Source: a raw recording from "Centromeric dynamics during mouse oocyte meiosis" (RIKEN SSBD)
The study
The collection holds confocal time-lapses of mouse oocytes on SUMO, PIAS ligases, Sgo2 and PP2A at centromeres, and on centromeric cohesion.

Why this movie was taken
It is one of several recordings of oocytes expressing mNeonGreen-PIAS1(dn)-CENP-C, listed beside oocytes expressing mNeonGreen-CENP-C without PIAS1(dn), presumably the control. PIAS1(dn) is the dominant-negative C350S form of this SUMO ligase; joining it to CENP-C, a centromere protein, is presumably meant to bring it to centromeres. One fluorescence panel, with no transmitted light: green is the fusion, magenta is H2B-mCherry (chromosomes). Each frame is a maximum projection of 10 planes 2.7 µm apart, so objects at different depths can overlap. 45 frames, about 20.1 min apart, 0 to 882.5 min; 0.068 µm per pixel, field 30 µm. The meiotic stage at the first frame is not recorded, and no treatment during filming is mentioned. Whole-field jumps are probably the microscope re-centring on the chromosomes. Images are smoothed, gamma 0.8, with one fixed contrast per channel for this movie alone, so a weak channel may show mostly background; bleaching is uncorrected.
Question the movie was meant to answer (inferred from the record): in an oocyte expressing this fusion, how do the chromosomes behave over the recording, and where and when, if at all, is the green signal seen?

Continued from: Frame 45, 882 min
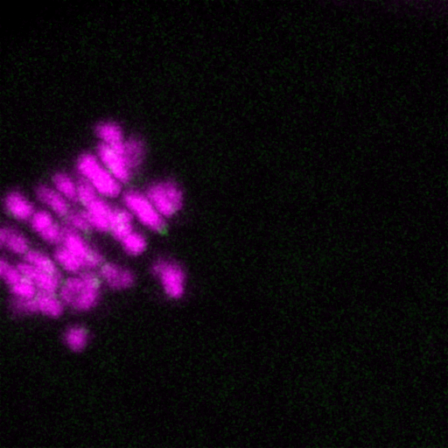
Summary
In mouse meiosis I, arm cohesion holds homologs together until separase cuts it; protected centromeric cohesin then keeps sisters paired until meiosis II. This oocyte began in prophase I, with decondensed chromatin around a large nucleolus and the diffuse fusion kept out of the nucleus (0 min). That exclusion was lost by 20 min, and condensed chromosomes followed by 40 min, so the envelope had broken down. Bivalents individualized, spread into a ring with centromeres inward (80 to 120 min), then stretched along a shared axis (140 to 201 min), presumably as an unlabelled spindle became bipolar. They stayed bi-oriented but staggered over about 16 to 23 µm until a loose band formed at 421 min. Homologs parted between 421 and 441 min, about 7 h after envelope breakdown. The sets clustered, the fusion briefly re-coated the chromatin (461 to 501 min), and by 521 min one set spread again without visible decondensation, indicating entry into meiosis II. From 562 min its chromosomes lay roughly parallel, yet slim bodies repeatedly left and rejoined them. No coordinated anaphase II occurred by 882 min, as expected in metaphase II arrest, but no stable plate formed either.

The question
The movie answers it partly. Localization is clear: the fusion shows only faint foci at 0 and 20 min, marks centromeres and arms at 40 to 60 min, and is largely centromeric by 160 min. It returns to arms from 461 to 501 min, leaves them by 521 min as its foci drop sharply, and then stays weak and centromeric to the end. Chromosome behaviour is also clear in outline: bi-orientation without a tight plate (201 to 401 min), homolog separation (441 min), and unstable meiosis II alignment (562 to 882 min). Sister separation remains unproven, because overlap and weak foci obscure pairing and some chromosomes leave the field. Companion recordings help: two oocytes expressing CENP-C alone kept nearly all meiosis II chromosomes together, although one of those recordings has many missing frames, while two more with the PIAS1(dn) fusion shed slim bodies as this one did. This links the meiosis II defect to PIAS1(dn), but the sample is small.

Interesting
1. The fusion coats arms soon after envelope breakdown, leaves them by 160 min, and returns for about an hour between the divisions. CENP-C alone follows the same course, so PIAS1's DNA-binding domain is not needed. The times of coating fit low CDK1 activity, which may favour broad CENP-C binding. The redistribution is clear; the mechanism is a guess. Measure CDK1 activity alongside the fusion, inhibit CDK1 acutely, and compare lower expression.

2. Bivalents stayed staggered for hours, yet anaphase I began within 20 min of a loose band. A CENP-C-only oocyte also stayed staggered for hours, so slow alignment need not come from PIAS1(dn). The checkpoint in meiosis I responds weakly to a few misaligned bivalents [PMC3898714], so bi-orientation may suffice without tight congression. I am moderately sure; tilt could exaggerate the disorder. Image microtubules and Mad2 in finer z-sections.

3. Slim meiosis II bodies with single foci wander and sometimes appear to reverse orientation (562 to 882 min). They could be single chromatids after partial loss of Sgo2-PP2A protection, or sister pairs attached to one pole. Their recurrence in companion oocytes, and near absence without PIAS1(dn), raises confidence in the defect to moderate; that they are chromatids is less sure. Count centromeres in chromosome spreads, stain Sgo2, PP2A and Rec8, and test rescue by centromere-tethered PP2A.

